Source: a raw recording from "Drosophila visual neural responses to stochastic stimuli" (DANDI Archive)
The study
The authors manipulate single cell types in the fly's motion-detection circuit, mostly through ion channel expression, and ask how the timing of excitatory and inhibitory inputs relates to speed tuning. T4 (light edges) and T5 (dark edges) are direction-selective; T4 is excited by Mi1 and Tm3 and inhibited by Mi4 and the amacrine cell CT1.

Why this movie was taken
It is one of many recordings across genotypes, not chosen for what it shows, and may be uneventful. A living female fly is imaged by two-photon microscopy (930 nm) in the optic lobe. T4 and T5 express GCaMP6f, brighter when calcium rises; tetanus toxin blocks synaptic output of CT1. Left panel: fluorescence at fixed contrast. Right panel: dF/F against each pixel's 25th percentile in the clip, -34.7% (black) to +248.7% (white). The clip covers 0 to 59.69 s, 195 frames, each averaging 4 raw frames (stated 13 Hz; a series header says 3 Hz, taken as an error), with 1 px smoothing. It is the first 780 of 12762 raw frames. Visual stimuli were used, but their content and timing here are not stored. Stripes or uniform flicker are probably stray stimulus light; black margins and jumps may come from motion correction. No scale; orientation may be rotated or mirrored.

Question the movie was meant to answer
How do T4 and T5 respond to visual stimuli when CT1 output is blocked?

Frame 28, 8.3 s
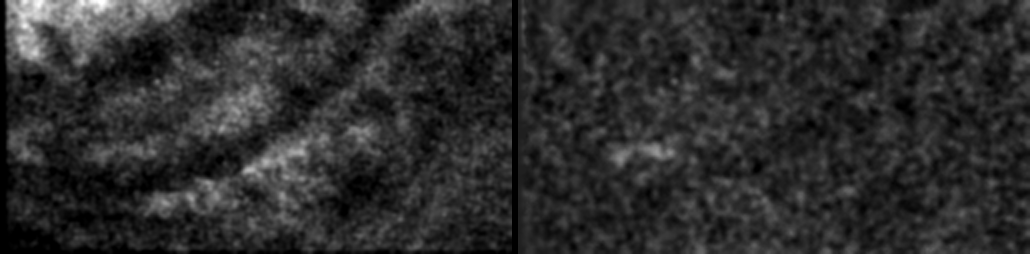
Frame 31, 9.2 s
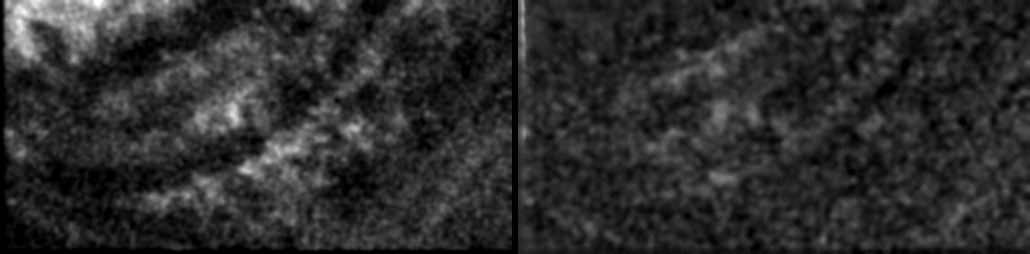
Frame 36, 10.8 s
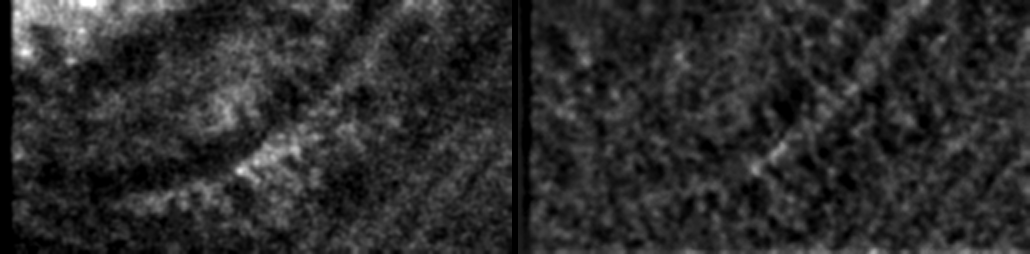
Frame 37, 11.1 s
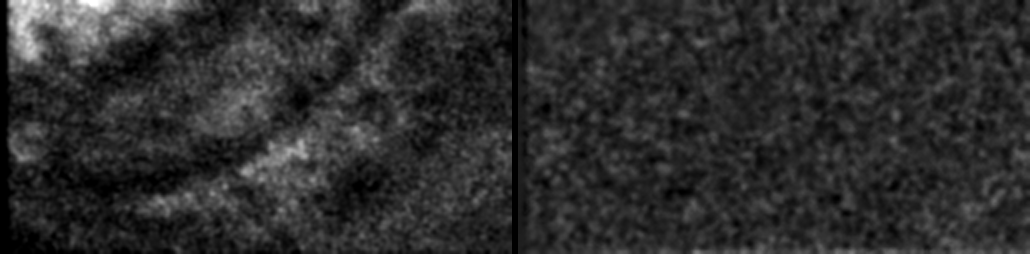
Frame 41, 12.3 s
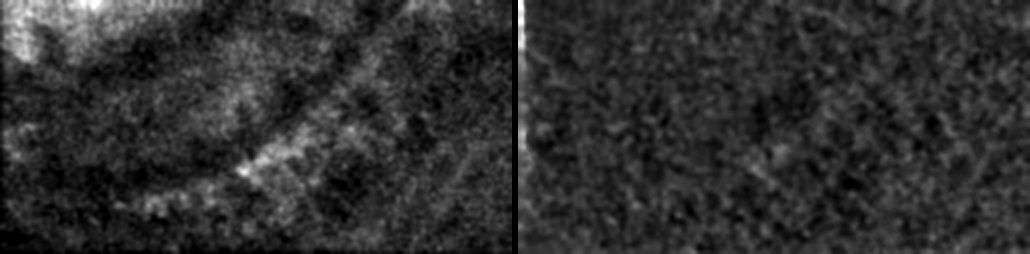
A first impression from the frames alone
T4/T5 processes in one band respond briefly at three glow onsets about 24.5 s apart. Seen: local dF/F rises begin at 8.3, 32.9 and 57.2 s. Each is within about 0.3 s of the return of an even field-wide glow, and each ends within about two seconds while the glow stays up. One dim site takes part each time. Established: T4/T5 excitatory inputs such as Mi1 and Tm3 adapt during steady light. Inference: a repeated visual stimulus excites a small set of columns, and these cells return to rest without CT1 output. The background lists neither the repetition nor the response. If the 13 Hz rate is wrong, all intervals rescale.

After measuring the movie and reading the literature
Fly motion cells flash at each light onset
Motion-sensing neurons of this fly brightened for one to two seconds at two clear returns of a repeating light stimulus, and faintly at a third, an ordinary visual response that may mark a slow bright edge crossing the scene they watch.

What cannot be tested comes first: there is no stimulus log, so whether a moving edge, a fade or something else was shown is inference; and the source paper could not be opened.

The first reader saw brief rises in labelled T4/T5 processes at three returns of a field-wide glow. Two of three are plain. A region picked from the first event alone peaks at +117%, +64% and +20%. The first two survive every background treatment; the third does not when the region is pooled. It is carried by a dim site at the lower-left end of the band, which responds in 3 of 3 events (+235%, +273%, +113%) and crosses threshold once elsewhere.

The glow is not a step. It climbs for about six seconds, holds, falls and repeats every 24.6 s or so, and 3 of 5 other recordings carry a similar schedule. It therefore probably belongs to the stimulus program. Responses start with the climb and are mostly over after one to two seconds, before the light has reached its plateau, though one patch lasts some five seconds.

Why so brief? Either a bright edge passes across each cell's patch of the scene, or the whole screen brightens and the cells adapt. I favour the edge, at about 65%. In a second fly with CT1 blocked, activity runs across the image over more than three seconds in one cycle, then appears nearly everywhere together in the next, as edges in different directions would produce. But the general test is mixed: peak time follows position in only 5 of 13 light ramps. In this fly 0 of 2 pass by peak time and 1 of 2 by half-rise time. My earlier, more lenient test overstated the order. Adaptation is thus neither shown nor excluded.

The band shows no large response when light falls, which would suit ON-selective T4 processes (established). The tile test would miss anything under about three quarters of the first event, so a small dark response remains possible and cell identity is untested.

Nothing here speaks to CT1. The one control opened, with CT1 intact, also responds in these ramps, and two full cycles in one fly cannot separate habituation from direction preference as a cause of the decline. Averaging and smoothing could not make timed local rises, but they limit timing to 0.31 s, and the excerpt cuts off the third cycle.

Edge-evoked and light-onset responses in this circuit are established. I judge this a real, ordinary visual response: stimulus locking supported, moving edge likely, adaptation and CT1 readings unproved. Stimulus logs aligned to all 12,762 frames would settle it.

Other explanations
1. Uniform brightening with adapting ON inputs (first reader): about 30%. Fits the shared onset here and the 8 of 13 unordered ramps; fits poorly the rec_15983083 sequence followed by synchrony.

2. A CT1-specific effect: about 3%. Untested; 1 of 1 control with CT1 intact also responds in these ramps, and no matched comparison was made.

3. Stray light counted as dF/F: rejected for events 1 and 2, which survive three kinds of background handling, are patchy and are absent from an unlabelled gap. For event 3 it is excluded only at the dim site.

4. Motion or focus: unlikely; the one large jump (10.8 s) follows event 1's peak, and jitter elsewhere gives no like event.

5. Spontaneous activity: unlikely for events 1 and 2; event 3 rests on one or two sites.

6. Processing: 4-frame averaging, 1 px smoothing and the per-pixel percentile baseline cannot create timed, local rises that are also seen in the fluorescence panel, which I used. Averaging does limit timing to 0.31 s. The excerpt cuts off the third ramp and leaves 2.1 cycles, so the decline could be an excerpt effect.

7. Habituation versus direction preference for the decline: not separable.

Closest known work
Nearest, PMC5582866 (opened, passages): T4 respond to brightness increments and T5 to decrements; moving ON and OFF edges are used to measure their direction selectivity by calcium imaging. Same: cells, method, edge-type responses. Differs: no CT1 block, known stimulus.

PMC13211874 (opened, passages): T4/T5 with inhibitory C2/C3 silenced; Mi1 gives a transient then a sustained plateau to light flashes. Differs: C2/C3, not CT1. Its Mi1 result is compatible with rival 1.

PMC8371135 (opened, passages): Tm9, Tm2 and CT1 bring ON information to T5. Differs: inputs to T5, not T4/T5 output without CT1.

PMC9474608 (source): attempted, unreadable.

Left as new: nothing established; only that one CT1-TNT fly's response fell over three presentations, untested against controls.

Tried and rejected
Pixel onset map in the main movie: position correlations at most 0.37. Tile-shuffle order test: too lenient because neighbouring tiles are not independent; replaced by patches, which weakened the sweep claim. Ramp fits fail in rec_15983179 and rec_15983083.

Absence of dark-phase response, narrowed: injected copies of event 1 are found by the tile test only at 75% of its size or more; 0-50% gives 0 tiles, so 0/312 tiles excludes only large responses. In event-1 pixels mean dF/F is 0.033 and 0.019 in the two falls, no more than 0.054 and 0.046 in the dark, with maxima 0.081 and 0.087. At the dim site the first fall (0.261) is above the plateau (0.158) and the second (0.143) is not, so a small OFF response there is not excluded.

Global spikes at 12.3 s (rec_15983295) and at 10.8-11.1 and 23.4 s (rec_15983097) cover about 50-84% of pixels and were not counted; rec_15983175 has a large early rise.

